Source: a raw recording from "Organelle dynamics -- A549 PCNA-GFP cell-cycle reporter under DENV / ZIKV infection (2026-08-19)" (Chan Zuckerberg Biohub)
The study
Live A549 human lung adenocarcinoma cells (ATCC CCL-185), endogenously tagged with PCNA-GFP and seeded at 70,000 per well, were left uninfected or infected with Dengue or Zika virus at MOI 5. They were imaged in 3D on the mantis label-free and light-sheet microscope. There are 25 fields per condition, one well each.

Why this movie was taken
It is one field of the uninfected control, well B2, a comparison for the infected wells. It was not chosen for what it shows and may be uneventful. Left: PCNA-GFP in white, a reporter of S-phase replication foci. Right: label-free phase of the same field, one plane. 67 frames, 30 min apart, from 5 h to 38 h after the other wells were infected; 0.227 µm per pixel. The fluorescence is a projection that may not span the whole cell depth, reduced in size and shown at gamma 0.55 with fixed contrast; the brightest parts can saturate. Bleaching, drift and focus are not corrected. Fields of one well can overlap, so they are not independent replicates. Virtual-stain channels are not shown.

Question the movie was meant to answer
How do the PCNA signal, the cell cycle and cell appearance behave over time without infection, for comparison with the infected wells?

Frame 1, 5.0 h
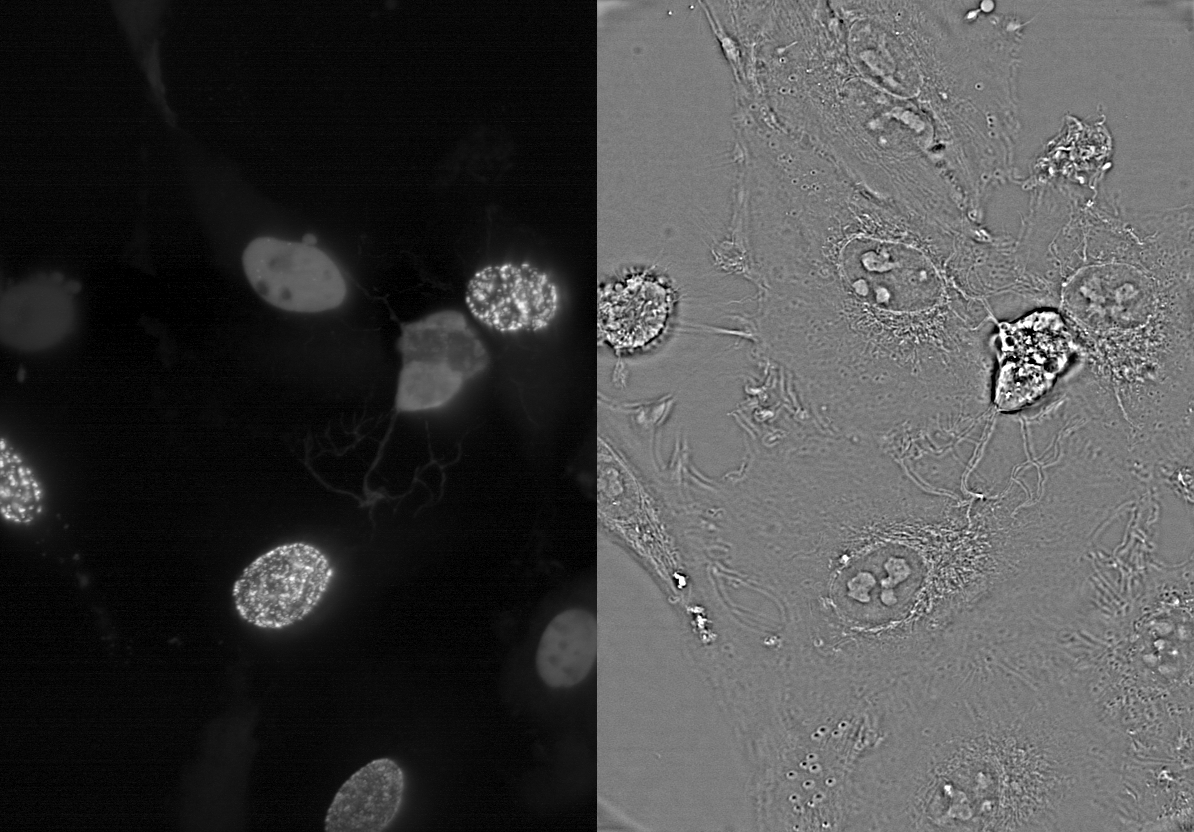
These A549 cells carry GFP on their own PCNA, the ring-shaped clamp that holds DNA polymerase on its template. From other work, PCNA is diffuse in G1 and G2 nuclei and gathers at replication sites in S phase. Its foci are typically fine and numerous early, favour the nuclear and nucleolar edges mid-S, and become fewer and larger late. This uninfected field asks how that cycle and cell form run without virus.

The population is unsynchronised. Four nuclei are replicating: the lower central one is packed with foci plus a punctate rim, which suggests mid S or later; the one beside the compact cell has coarser, brighter foci, perhaps further along; one at the bottom is finely granular, and another is cut by the edge. Two nuclei hold diffuse PCNA, the upper central one with nucleoli excluded; one frame cannot separate G1 from G2. Two elongated cells at the top show nuclei in phase but almost no PCNA signal, possibly quiescent, poorly tagged or outside the projection.

The compact, granular cell has drawn in, leaving branched fibres; PCNA-GFP fills its body and those fibres. It could be in or near division, or sick and shrinking, as could the rounded cell at the left edge. The spread cells look healthy.

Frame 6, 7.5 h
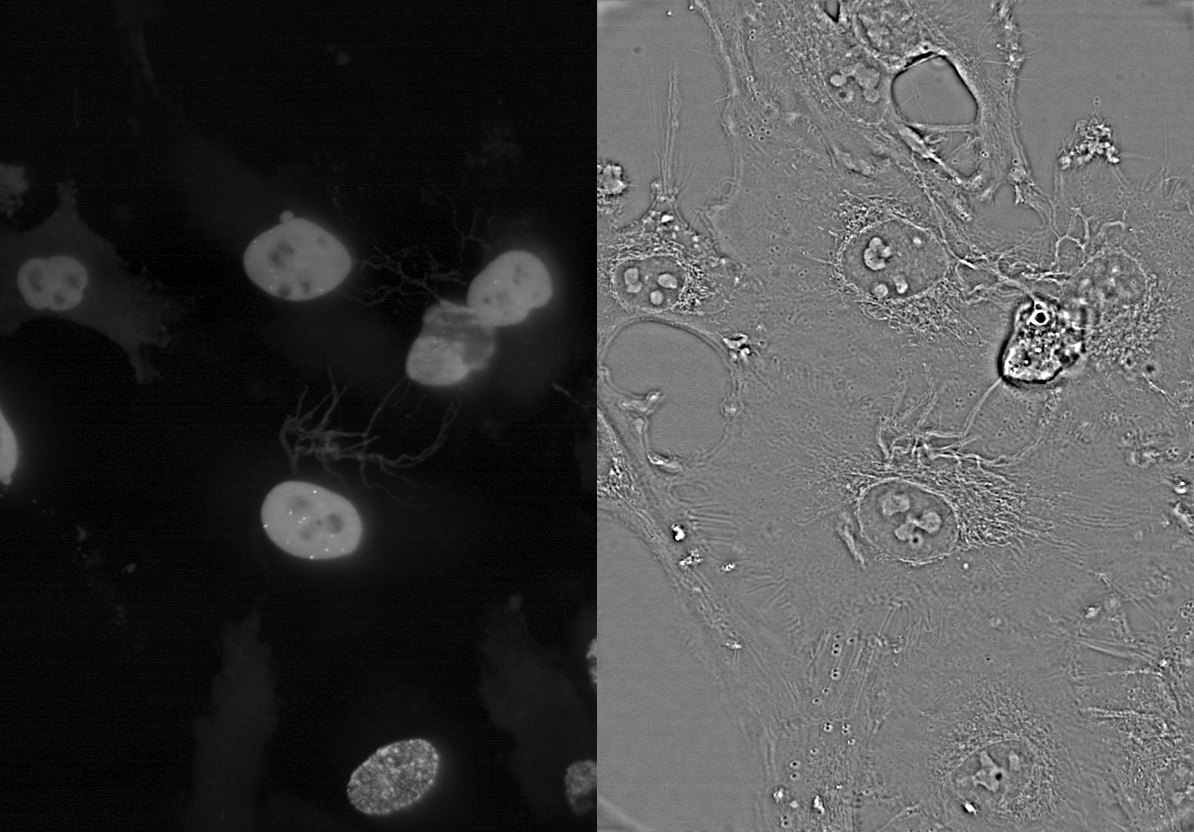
Three cells finish replicating their DNA, and PCNA lets go of chromatin. In the lower central nucleus, dense foci coarsen into fewer, larger clusters by 6.5 h. Only scattered spots remain at 7.0 h, and by 7.5 h PCNA is nearly diffuse with the nucleoli showing as dark voids. The clamps are probably being unloaded as the last late-replicating chromatin is copied. The nucleus beside the compact cell and the one at the left edge became mostly diffuse by 6.0 h, so their history places them in G2.

The dim nucleus at the right edge turns granular between 6.0 and 6.5 h, so it was in G1 and has entered S; it is now slipping out of the field. A second nucleus comes in below it at 7.5 h, already granular, so its S phase began earlier and out of view. The bottom nucleus is still finely granular.

The rounded left cell flattens and shows a lobed nucleus with several nucleoli, which argues against dying and suits re-spreading after mitosis, though no division was seen. The compact cell stays undivided, making normal mitosis less likely. Near the top, a gap widens, probably as cell margins retract.

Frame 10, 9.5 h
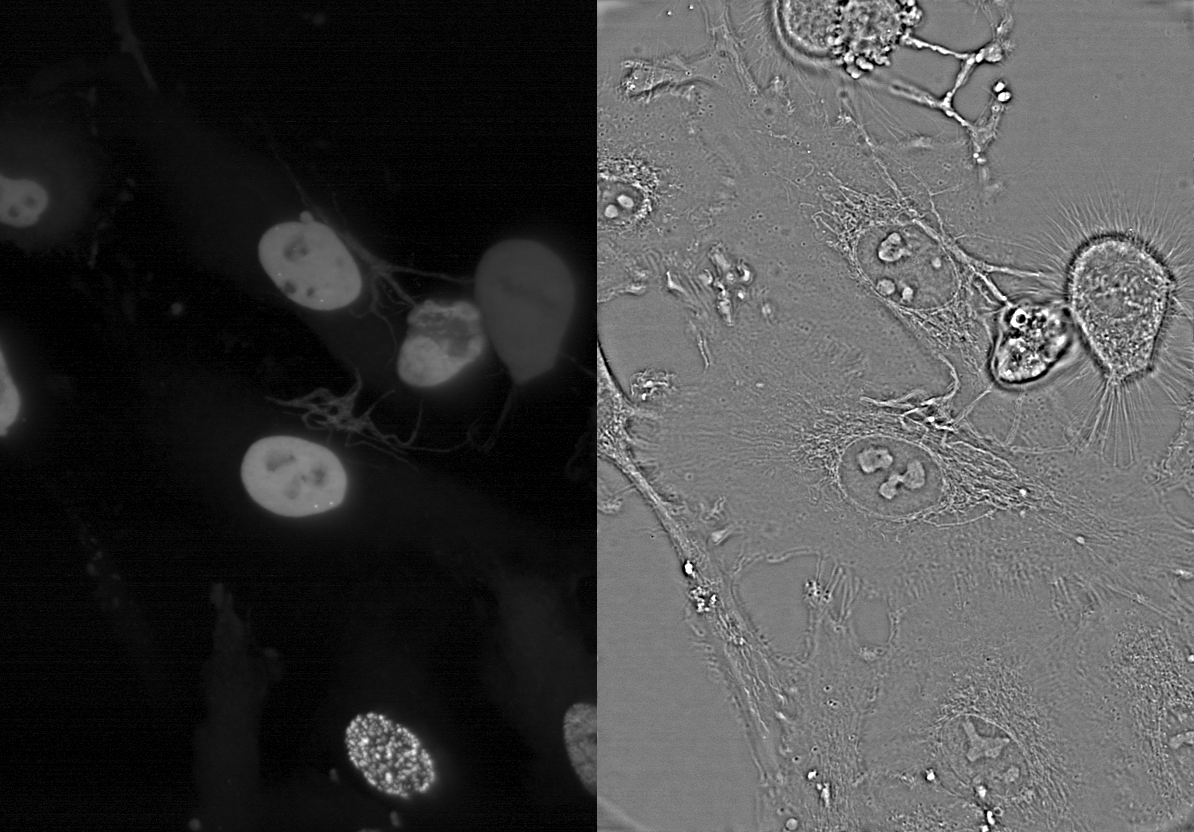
The cell beside the compact cell enters mitosis. At 9.0 h it was still spread with an intact nucleus; by 9.5 h it has rounded up, left radiating retraction fibres, and lost its nuclear outline and nucleoli. PCNA now fills the whole cell at lower intensity, as expected once the nuclear envelope breaks down and nuclear protein mixes with cytoplasm. A faint PCNA-poor band across its middle is probably chromosomes gathering at the plate. This supports the G2 call and puts its G2 at roughly 3 h.

Foci in the bottom nucleus grow coarser and brighter from 8.5 h, so S phase is advancing, probably as larger, later-replicating domains take over. The lower central nucleus keeps only a few edge spots, so replication is nearly finished.

The lobed-nucleus cell on the left draws in its long tail by 9.0 h and moves upward. At the top, a rounded, bleb-covered cell on branched fibres shows almost no PCNA; mitosis or detachment are both possible.

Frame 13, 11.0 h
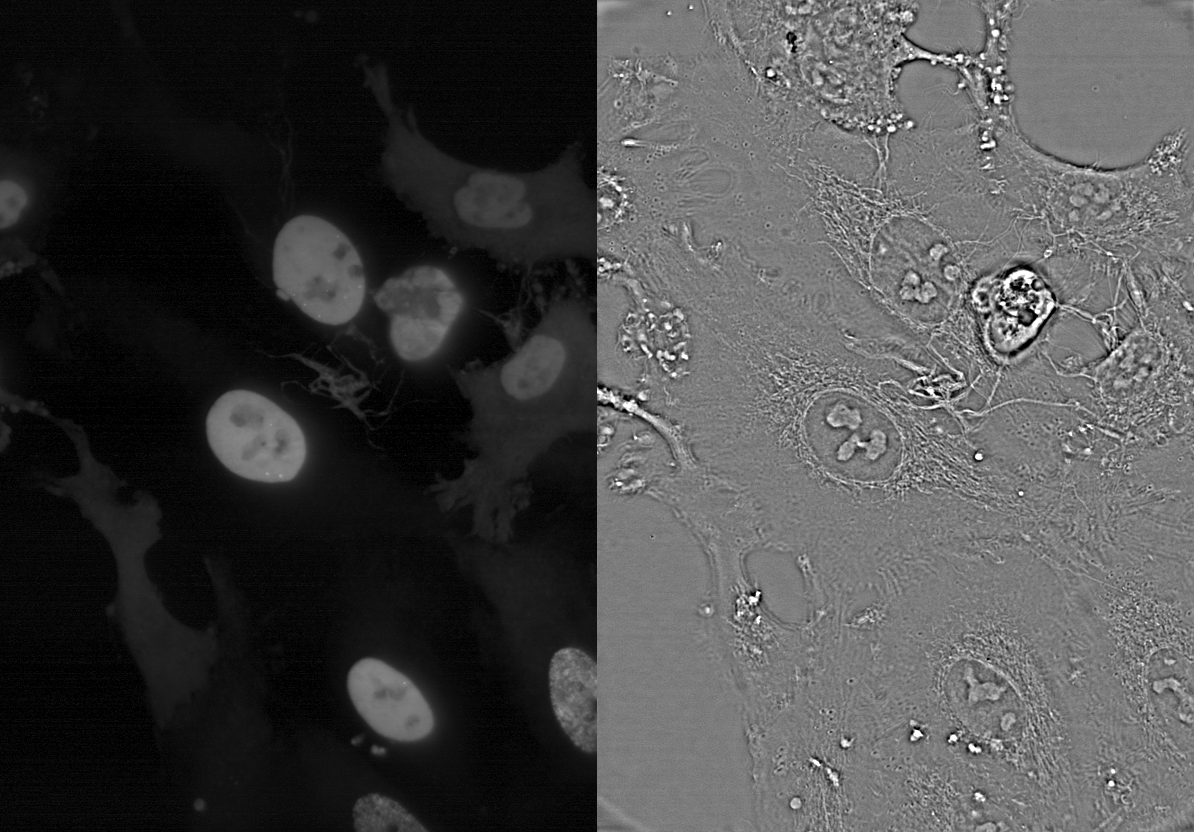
The rounded cell completes mitosis, and its two daughters enter G1. By 10.0 h it has split into two bodies with ruffled, blebbing edges. By 10.5 h each has a PCNA-filled nucleus, and both are spreading by 11.0 h. PCNA is probably being re-imported through the rebuilt nuclear envelope, though much still fills the cytoplasm. Rounding to re-spreading took under 2 h, so the compact cell, undivided for at least 6 h, is not passing through a normal mitosis; arrest or damage are both possible.

The bottom nucleus finishes S phase abruptly: dense, coarse foci at 10.0 h become scattered spots by 10.5 h and diffuse PCNA by 11.0 h, so it is now in G2. The right-edge nucleus remains granular, still replicating. The lower central nucleus has kept a few tiny spots for hours, perhaps very late replication or repair sites.

A second cell probably enters mitosis at the left edge. Its bright G2 nucleus is present at 9.5 h but gone by 10.0 h, about 4 h after it left S phase, and blebbed, PCNA-filled processes then spread from that spot; the division itself is out of view. The blebbed cell at the top re-spreads with nucleoli visible, arguing against detachment.

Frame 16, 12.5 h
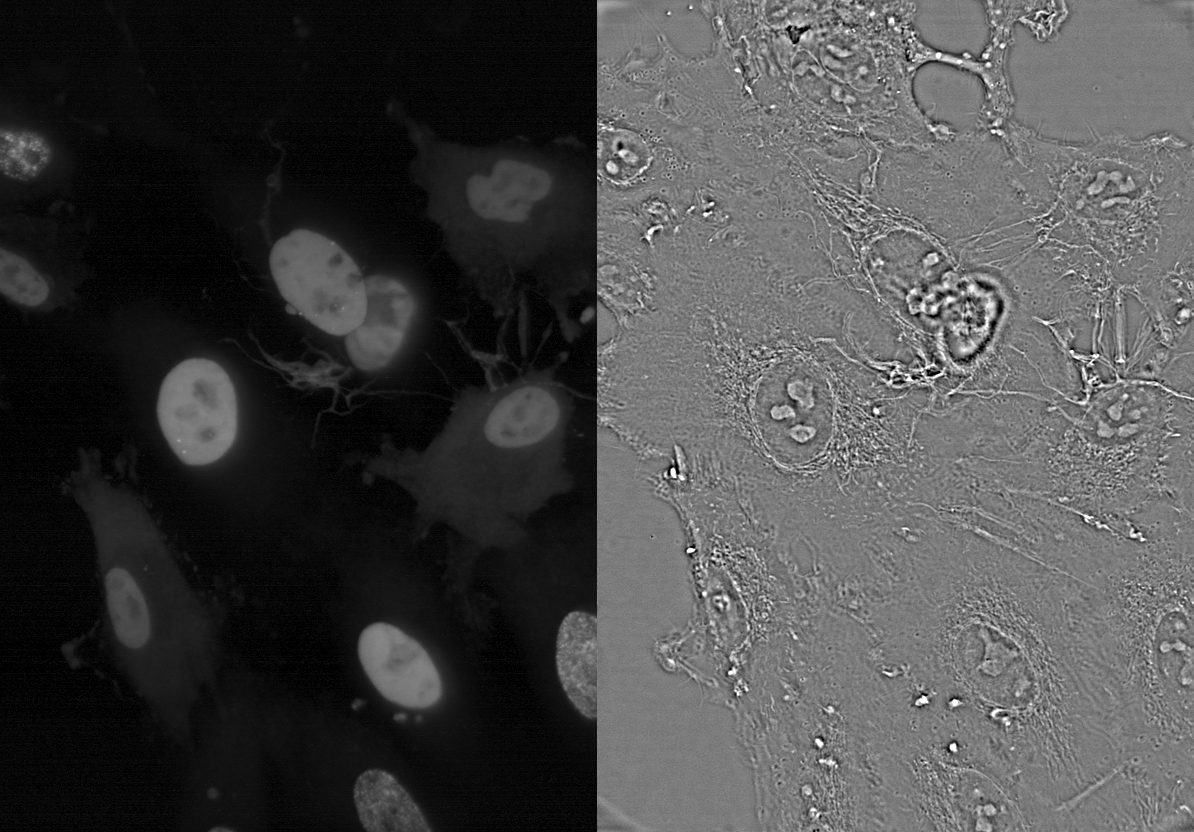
The new daughters settle into early G1 and spread as separate cells, still strung together by thin fibres. Their nuclei are better defined, with dark nucleoli, yet PCNA remains dim there and plentiful in the cytoplasm, so re-import or new synthesis is probably incomplete.

Two more cells crawl in from the left edge, where a G2 nucleus had just disappeared. One nucleus enters the PCNA-filled process by 11.5 h and follows the leading sheet downward; a second appears above it by 12.0 h behind a blebbed margin. Both have dim nuclei and PCNA-filled cytoplasm, so they are probably sisters from that hidden division.

The lobed nucleus at the upper left edge changes from diffuse PCNA at 12.0 h to bright foci at 12.5 h, so it has entered S. If its rounding at 5.0 h was the end of a mitosis, its G1 lasted about 7 h. Its foci look coarse for early S, so projection depth may have hidden a slightly earlier start. The right-edge nucleus is still in S after at least 5 h, its foci now more distinct.

The lower central cell remains in probable G2 with a few spots. The compact cell, still undivided, slides against the upper central cell.

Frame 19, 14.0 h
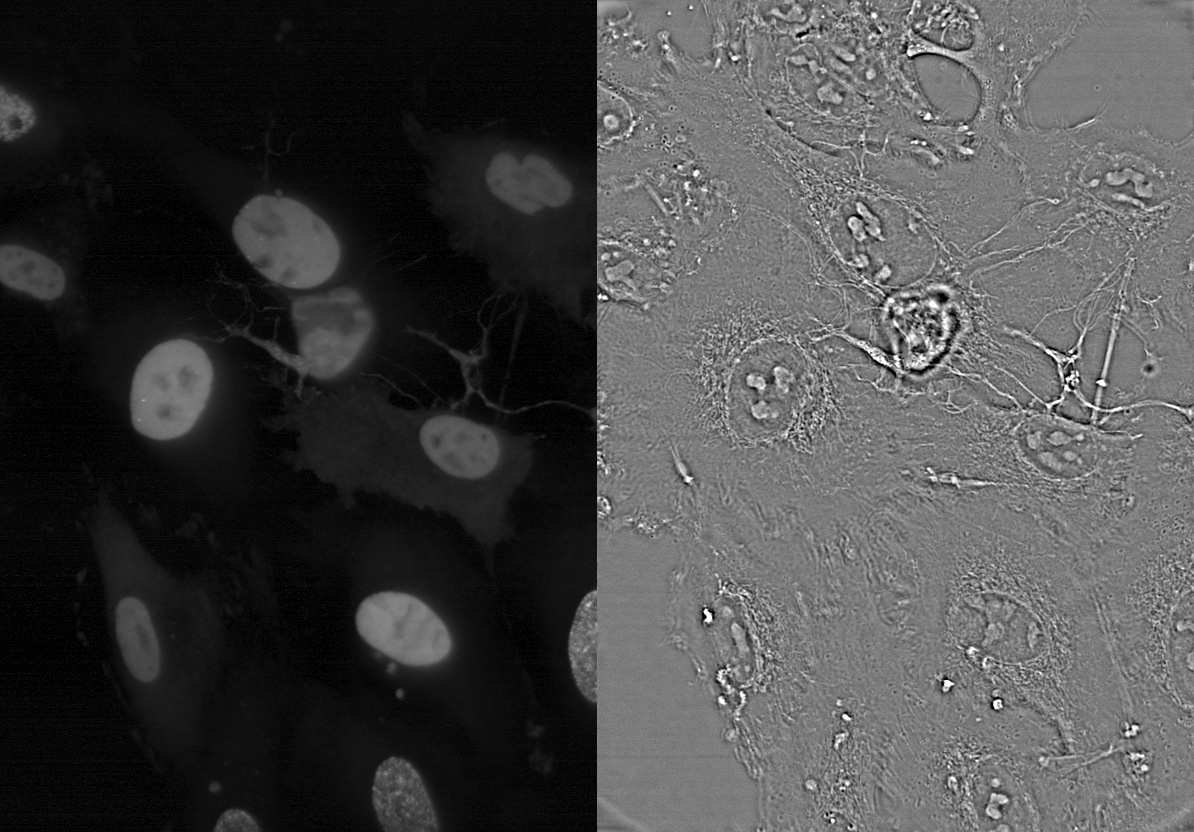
The lower of the two daughters polarises and starts to migrate as G1 proceeds. From 13.0 h it pushes a broad, ruffled sheet toward the lower central cell, its nucleus moves the same way, and the rear tapers into a tail. This suggests actin-driven protrusion at the front with contraction behind. PCNA stays diffuse and still fills its cytoplasm, so replication has not begun about 4 h after division. Its sister also shows no foci.

The right-edge nucleus remains granular at least 6.5 h into S, and two nuclei at the bottom edge are also finely granular, so replication continues across the population. The cell that left S by 11.0 h keeps an intact, diffuse nucleus after 3 h, while the lower central one, with its few spots, has lingered in probable G2 for over 6 h. G2 length therefore varies here.

The upper central nucleus pulls away from the compact cell, which stays rounded, with PCNA-poor patches. Mitotic arrest and damage both remain possible for it.

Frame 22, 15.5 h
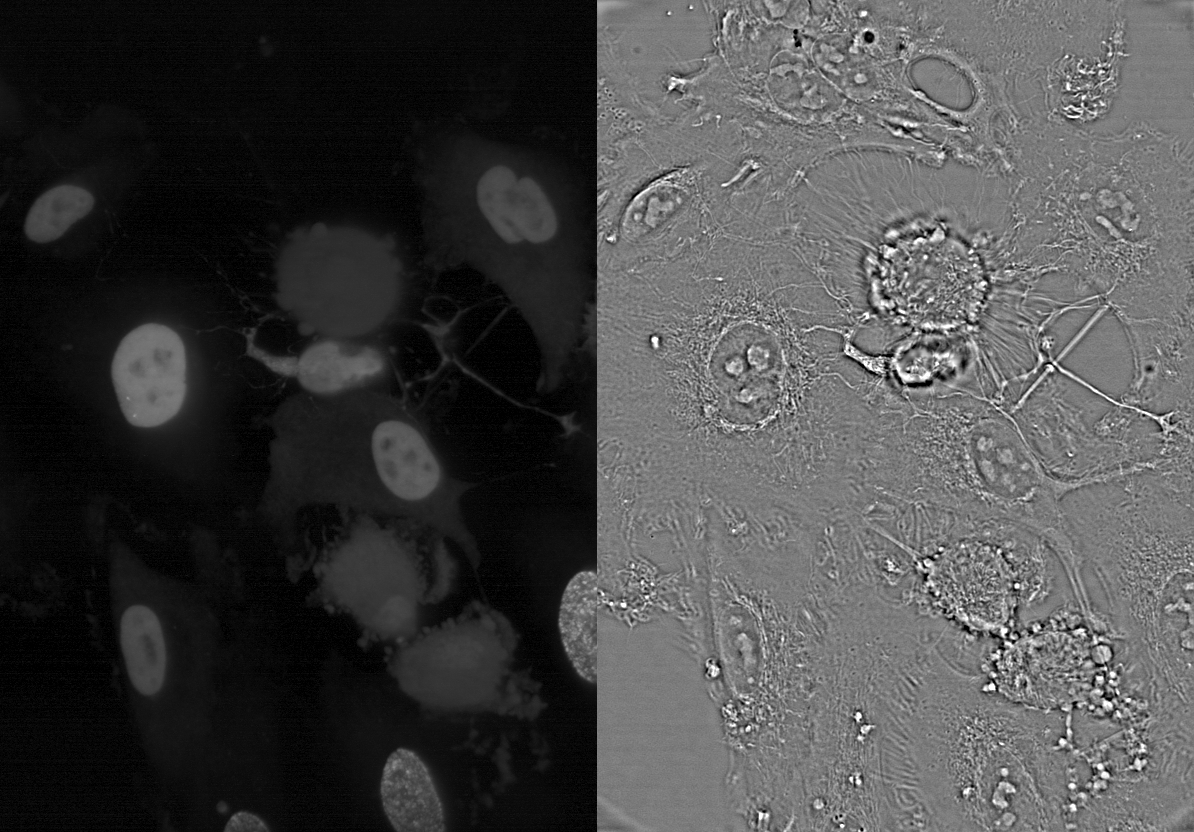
Two G2 cells commit to mitosis within an hour of each other. The cell that left S phase by 11.0 h still has an intact nucleus at 14.5 h. By 15.0 h it is a smooth sphere with PCNA spread throughout, indicating nuclear envelope breakdown, and by 15.5 h it has split into two blebbing bodies. Its G2 lasted roughly 3.5 to 4 h, close to the first divider's. The daughters still lack clear PCNA-filled nuclei, so re-import has probably barely begun.

The upper central nucleus becomes round at 15.0 h, then loses its outline and nucleoli by 15.5 h as the cell rounds up on retraction fibres. With no S phase seen since 5.0 h, it was most likely already in G2 then, making that G2 at least 10 h, much longer than its neighbours'. As it rounds, the compact cell flattens against it, perhaps squeezed.

The migrating daughter shows no foci about 5.5 h after division, whereas the right-edge nucleus remains granular after at least 8 h in S. The lower central cell still keeps its few spots, undivided.

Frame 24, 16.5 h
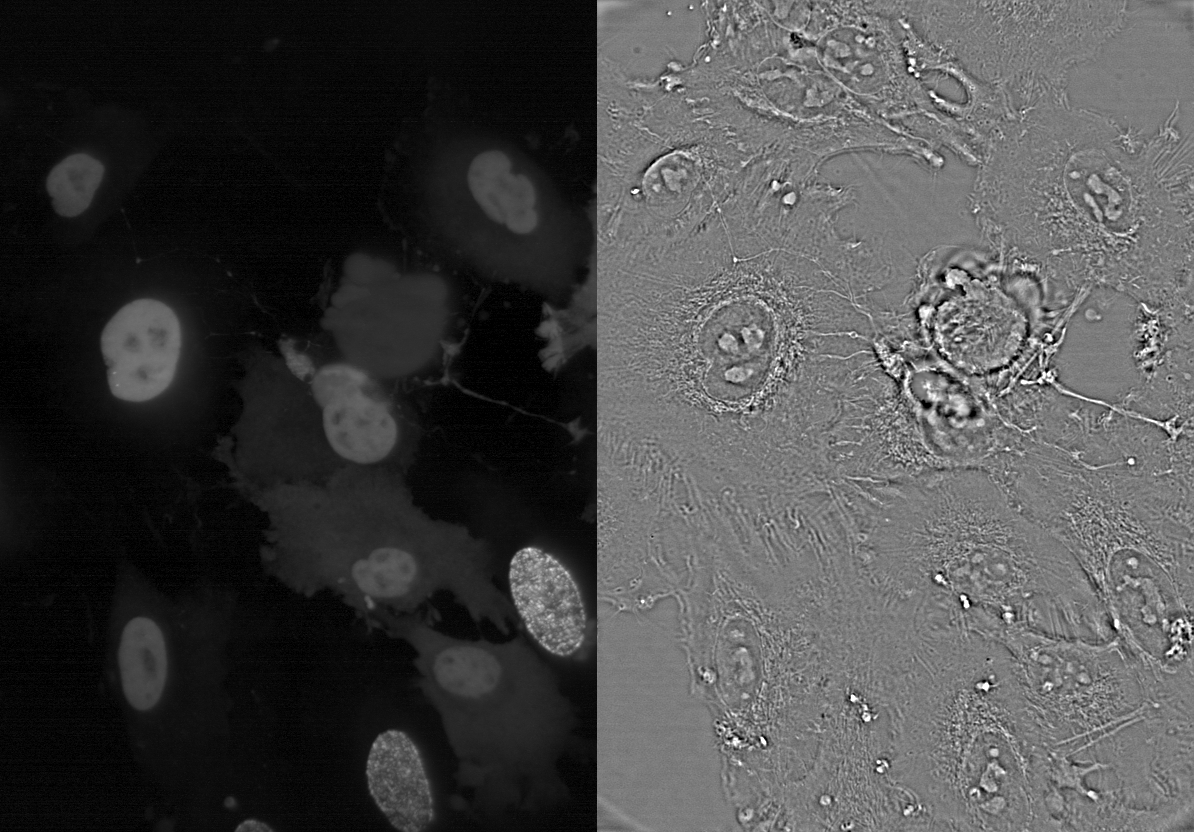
The newest daughters rebuild their nuclei and enter early G1, while the upper central cell is still in mitosis. By 16.0 h the daughters' blebs have given way to broad, flat sheets, and each nucleus has nucleoli and holds more PCNA than its cytoplasm, as expected once nuclear import resumes. A bright speck between them may be a remnant of the cytokinetic bridge. The upper central cell remains round and undivided at least an hour after losing its nuclear outline, longer than the two earlier dividers. Its margin now bulges into large lobes, probably cortical blebs, but this delay alone does not show arrest.

The right-edge nucleus, now nearly whole in view, carries bright, coarser foci after at least 9 h in S. The lower nucleus also coarsens, so both are probably advancing beyond early S.

The older migrating daughter retracts its tail and moves its nucleus under the compact cell, which now lies over it; its PCNA stays diffuse. The long-lingering probable G2 cell still keeps its spots.

